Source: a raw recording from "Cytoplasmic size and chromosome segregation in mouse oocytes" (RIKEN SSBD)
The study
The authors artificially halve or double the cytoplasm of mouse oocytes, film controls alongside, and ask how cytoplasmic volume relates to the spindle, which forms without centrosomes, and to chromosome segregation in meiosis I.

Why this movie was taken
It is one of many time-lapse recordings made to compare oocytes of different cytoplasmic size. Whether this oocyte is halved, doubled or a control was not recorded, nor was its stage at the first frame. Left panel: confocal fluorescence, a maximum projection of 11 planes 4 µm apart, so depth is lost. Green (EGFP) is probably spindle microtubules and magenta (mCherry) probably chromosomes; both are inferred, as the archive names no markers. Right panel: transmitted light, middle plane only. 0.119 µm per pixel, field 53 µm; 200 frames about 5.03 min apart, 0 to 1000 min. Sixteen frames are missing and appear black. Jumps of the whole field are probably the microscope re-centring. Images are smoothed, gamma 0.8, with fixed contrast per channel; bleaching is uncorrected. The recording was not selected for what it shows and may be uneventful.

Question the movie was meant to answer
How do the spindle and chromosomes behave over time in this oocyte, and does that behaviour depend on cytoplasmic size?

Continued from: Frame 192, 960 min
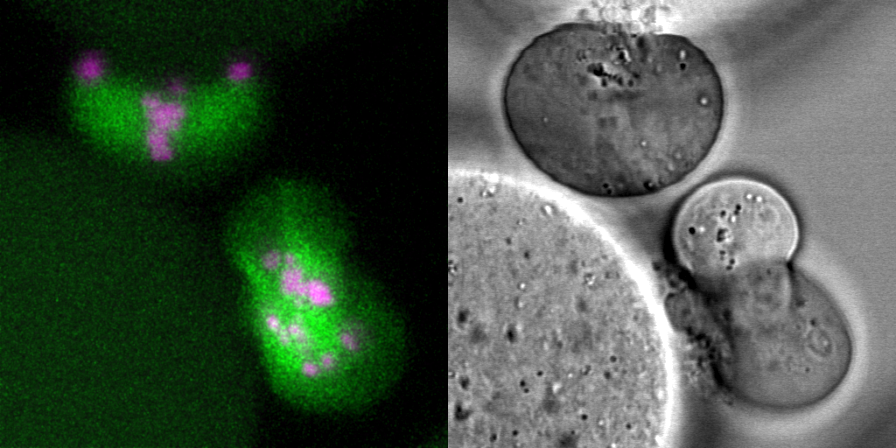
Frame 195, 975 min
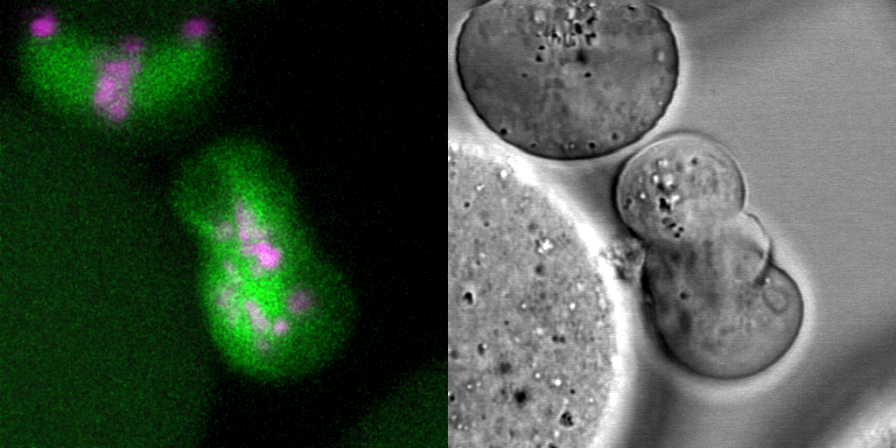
The upper small cell holds its metaphase-like layout without segregating chromosomes. The band keeps its place, and the outlying bodies remain about 18 µm apart, each roughly 11 µm from it, so their separation has levelled off. The probable microtubule marker flanks the band in a crescent with an outlier near each tip. The marker falls within about 3 µm of the crescent to the level of the oocytes' cytoplasm, much as around their own spindles. This favours a curved spindle with chromosomes stranded near its poles over organelle-poor cytoplasm rich in unpolymerised tubulin, although the crescent does avoid the granule-rich side.

The lower cell shows a third, smooth bulge about 9 µm across in the notch between its lobes, so my two-lobed description was incomplete. It becomes clear between 965 and 970 min, either as a bleb or as an existing lobe rolling into focus. Meanwhile, the chromosomes near the junction form a string that lengthens from about 6 to 9 µm, reaching toward the smaller lobe along a faint streak of marker. Local microtubules may be drawing them out, but tilt could do the same. No organised poles, plate or segregation is visible in this cell.

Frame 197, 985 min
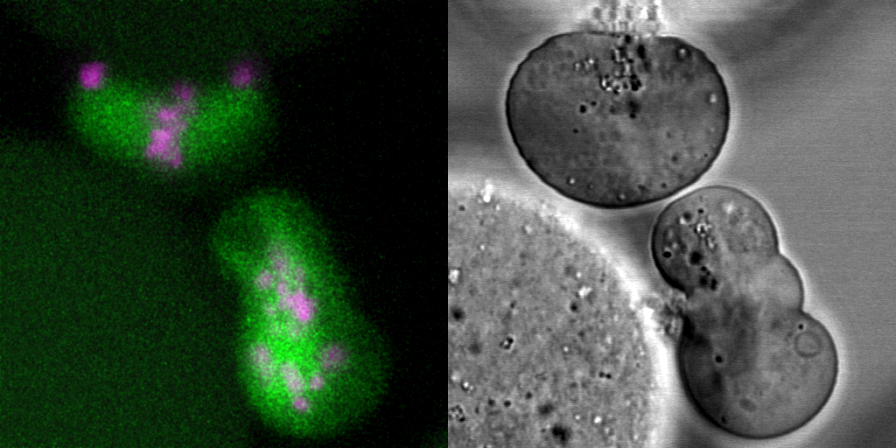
Neither small cell begins segregation, and the upper one keeps its chromosomes metaphase-like. Its two outlying bodies remain about 18 µm apart, each still roughly 11 µm from the band. They sit near the cortex, just beyond the marker crescent, so if a spindle is present it is neither recapturing them nor carrying them further. The band resolves into more separate bodies without lengthening, which could be tilt or slight loosening rather than anaphase.

In the lower cell, the chromosome string stops extending and resolves into several bodies scattered near the junction, weakening my suggestion that microtubules were drawing it toward the smaller lobe. The other bodies nearly keep their arrangement around a persistent marker-rich centre, perhaps local microtubules without focused poles. The middle bulge persists and its outline comes into focus with those of the two outer lobes. Since blebs in other cells usually retract within minutes, this favours a stable lobe over a transient bleb. The notches do not deepen visibly, so cytokinesis remains unsupported.

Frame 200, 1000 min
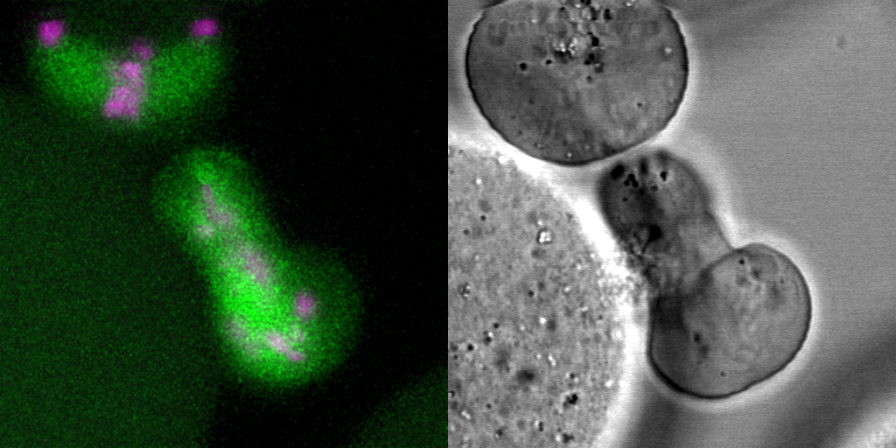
The recording ends with neither small cell having segregated its chromosomes. The upper cell keeps its metaphase-like layout, with the outliers still about 18 µm apart and the band no longer than before, so its probable spindle is stalled or arrested rather than entering anaphase.

In the lower cell, the chromosome string lengthens again, reaching about 13 µm through the neck into the smaller lobe along a continuous streak of probable microtubule marker. This revives the idea, weakened at 985 min, that local microtubules draw chromosomes out, and suggests the lobes share cytoplasm. Rolling is an equally good explanation: granules shift toward the smaller lobe's tip, the larger lobe comes to overlap the neck, and the middle bulge flattens into its side. The bulge's stability is therefore less certain than I claimed. One chromosome body sits apart in the larger lobe's marker-poor region.

With no oocyte of known, different volume to compare, this movie alone cannot settle whether cytoplasmic size matters.

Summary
Mouse oocytes divide without centrosomes: microtubules gather around condensed chromosomes, motors make the array bipolar, and bivalents align before cohesin cleavage. The first oocyte was in prophase I at 0 min and probably lost its nuclear envelope between 15 and 25 min. Imaging then moved to a neighbour already past that step. There, microtubules gathered among clumped chromosomes (40 min), a bipolar barrel formed (146 min), and one probable bivalent lay near a pole (251 min) and had congressed by 271 min. About 20 bodies formed a plate by 397 min. At 417 min they resolved into more, smaller, partly paired bodies, probably anaphase onset; the masses were 22 µm apart at 432 min and 32 µm at 442 min, divided between oocyte and polar body. Microtubules were weakest near 513 min and regrew by 538 min, and the same oocyte held a meiosis II spindle with an aligned band to 698 min without anaphase. From 719 min two small cells, probably polar bodies, kept condensed chromosomes without segregating them. One, probably this oocyte's polar body, held a metaphase-like, spindle-like array from 744 min; the other stayed disorganised and lobed to 1000 min.

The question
The movie largely answers how spindle and chromosomes behave in one oocyte, and does not answer whether size matters. Frames from 40 to 412 min show spindle assembly, alignment and recovery of a misplaced chromosome; 417–482 min show anaphase and cytokinesis without an obvious laggard; 538–698 min show entry into meiosis II. Segregation accuracy cannot be judged, because the chromosomes were not counted afterwards. The oocyte is about 60 µm across, roughly half the volume of a 75 µm cell, but its treatment is unknown. Oocytes in three sibling recordings also measure about 56–62 µm, so they offer no contrast in size. The small cells differ in origin, cell-cycle state and health as well as volume.

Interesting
First, the upper small cell holds two chromosome bodies beyond a compact band, similarly at 759 and 1000 min. They may be stranded near the poles of its spindle, perhaps with faulty attachments. The layout is clear; the mechanism is a guess. Kinetochore and tubulin staining, plus cold treatment to reveal stable fibres, would test it.

Second, this small cell probably builds its own spindle. Its microtubule marker is confined to a curved mass about 20 by 8 µm, with a chromosome band across it and surrounding cytoplasm no brighter than the oocytes'. When the mass looked short and the chromosomes spread (869–884 min), the cell had probably rolled. Confidence is moderate, because fibres are unresolved. Nocodazole, or higher-resolution tubulin imaging, would test it. The lower cell is brighter throughout, for unknown reasons.

Third, chromosomes in the lower small cell line up through the neck between lobes by 1000 min. Microtubules may draw them through shared cytoplasm, but rolling fits equally well, so confidence is low. Full-depth imaging, photobleaching across the neck and microtubule depolymerisation would decide.

